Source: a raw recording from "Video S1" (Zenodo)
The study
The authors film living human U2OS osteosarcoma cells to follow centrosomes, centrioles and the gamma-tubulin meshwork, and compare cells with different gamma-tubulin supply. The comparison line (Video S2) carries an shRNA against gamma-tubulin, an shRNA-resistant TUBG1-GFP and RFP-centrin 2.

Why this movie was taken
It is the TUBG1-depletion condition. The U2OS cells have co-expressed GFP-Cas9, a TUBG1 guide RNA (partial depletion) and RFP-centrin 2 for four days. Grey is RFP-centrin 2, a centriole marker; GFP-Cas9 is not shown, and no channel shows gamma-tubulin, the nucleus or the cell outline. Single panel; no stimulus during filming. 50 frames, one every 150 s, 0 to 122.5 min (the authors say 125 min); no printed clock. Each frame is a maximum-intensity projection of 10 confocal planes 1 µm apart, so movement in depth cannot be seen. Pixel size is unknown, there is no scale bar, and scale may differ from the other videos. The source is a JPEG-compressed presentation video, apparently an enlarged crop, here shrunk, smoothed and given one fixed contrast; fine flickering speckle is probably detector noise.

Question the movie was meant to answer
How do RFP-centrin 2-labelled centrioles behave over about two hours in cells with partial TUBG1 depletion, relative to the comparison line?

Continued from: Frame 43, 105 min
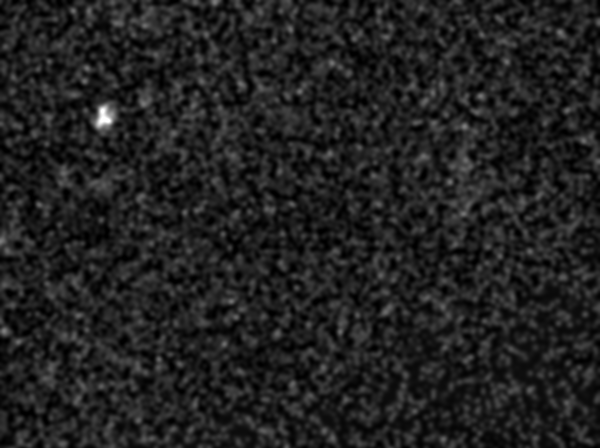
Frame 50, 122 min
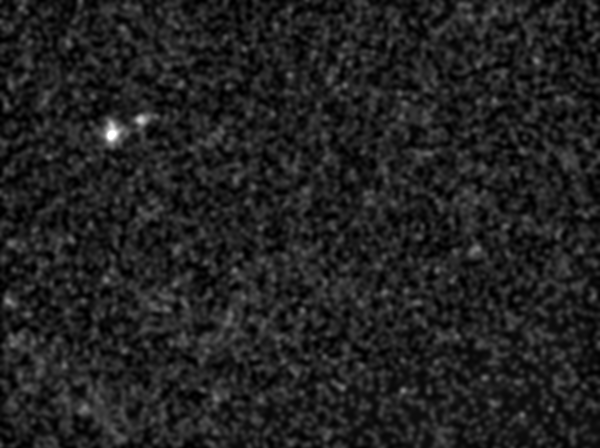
The centriole-containing site ends the movie still in one piece, after a net travel of about 80–90% of its width. Its earlier steps partly cancel; the fastest, about two-thirds of a width, comes in the last 2.5 min. The faint neighbour moves in nearly the same direction and by a similar amount in that step, so cell movement, cytoplasmic flow or stage shift could carry both.

Their spacing reaches about 2.5 site widths at 110 min, the widest gap so far, with the neighbour clearly visible and dark cytoplasm between. It then closes steadily over 12.5 min to about 1.4 widths, roughly 25% below its 105-min value but still near its 98-min value. The extreme stretch was therefore transient, while the closer spacing of 88–92 min has not returned. A slack or elastic link, or two unlinked bodies jostled by microtubule and actin forces, would fit. If the neighbour is a centriole, this could be a brief loosening of cohesion; in other work, untreated U2OS centrioles also split and rejoin (PMC5918241), so it need not reflect TUBG1 loss. The neighbour also recovers a bright core, again favouring depth changes over centrin loss.

The two-lobed core becomes a compact one with a dim, tapered arm, probably tethered centrioles turning. Over two hours the site wanders without visible splitting of its own signal, but this movie alone cannot show whether TUBG1 depletion changed that motion.

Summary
The interphase centrosome is held by microtubules nucleated at gamma-tubulin, by dynein and actin, and by a tether between its centrioles; the study adds a gamma-tubulin meshwork. Here RFP-centrin 2 marks one dominant, probably centriole-containing site and a fainter neighbour, in a cell with presumed partial TUBG1 depletion. The site shifted early, lying just over one site width from its start at 12 min. It then wandered in uneven, often reversing steps. It strayed about 1.5 widths from its 12-min position at 90 min but lay within about a quarter of a width of it at 122 min. Steps of about half a width or more came at 0–2, 20–22, 28–30, 88–90, 92–95 and 120–122 min, so fast movement was scattered through the movie. Spacing from the neighbour was mostly 1–1.7 widths until about 100 min, reached about 2.5 at 110 min, then closed to about 1.4. The main site changed shape repeatedly, with second peaks at 20, 88 and 102 min, but never visibly broke apart. Its centrin signal fell by roughly a fifth between the first and last 25 min, which bleaching, depth or loss of centrin could explain. Fluctuating cytoskeletal forces on a loosely held assembly probably explain the motion, although cell movement and hidden depth changes contribute uncertainty.

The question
The movie answers only partly. Centrin-marked centrioles probably remained gathered at one site for two hours. Their displacement grew for about 20 min and then levelled off near one site width, so the site explored a limited region. In Video S2 the tracked centrosome instead kept travelling mostly one way, about ten times its own TUBG1-GFP width, partly together with a shifting nucleus. That contrast in the form of motion does not depend on the unknown scale. However, it compares one cell with one cell, with different labels and with no cell outline or nucleus shown here, so it cannot be assigned to TUBG1 depletion. Whether mother and daughter kept normal cohesion is unclear, because they are unresolved and the faint neighbour could itself be a centriole. Even a brief split would not be diagnostic, since untreated U2OS centrioles split and rejoin in other work (PMC5918241). The gamma-tubulin level of this cell is not shown.

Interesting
1. The line from site to neighbour turned by roughly 70–80 degrees between 0 and 65 min, mostly in the first half hour, then stayed within about 40 degrees to the end. Spacing stayed moderate through most of this, with one wide excursion at 105–112 min. A flexible link or local cytoplasmic rotation could explain it. Confidence: moderate for turning, low for a link. Test: 3D tracking with nuclear and cell markers, with and without rootletin or C-Nap1 depletion.

2. The neighbour nearly vanished at 70, 95 and perhaps 105 min, yet recovered. It may be a satellite cluster, since endogenous centrin 2 resembles the satellite protein PCM1 in staining (PMC6627235), or a weakly labelled centriole moving through depth. Confidence: moderate for recovery, low for identity. Test: fast z-stacks, then CEP164, centriolin and PCM1 staining.

3. A second peak recurred about half a site width from the core. It could be a paired centriole turning into view, a procentriole or satellite material. Confidence: low to moderate. Test: expansion microscopy of the same cell with acetylated tubulin and SAS-6.

4. A dim distant particle travelled about four site widths, mostly one way, between 15 and 50 min, while the centriole-containing site stayed nearby. Selective transport or flow could carry it. Confidence: moderate for the track, low for its identity. Test: live PCM1 and microtubule markers, with and without dynein inhibition.

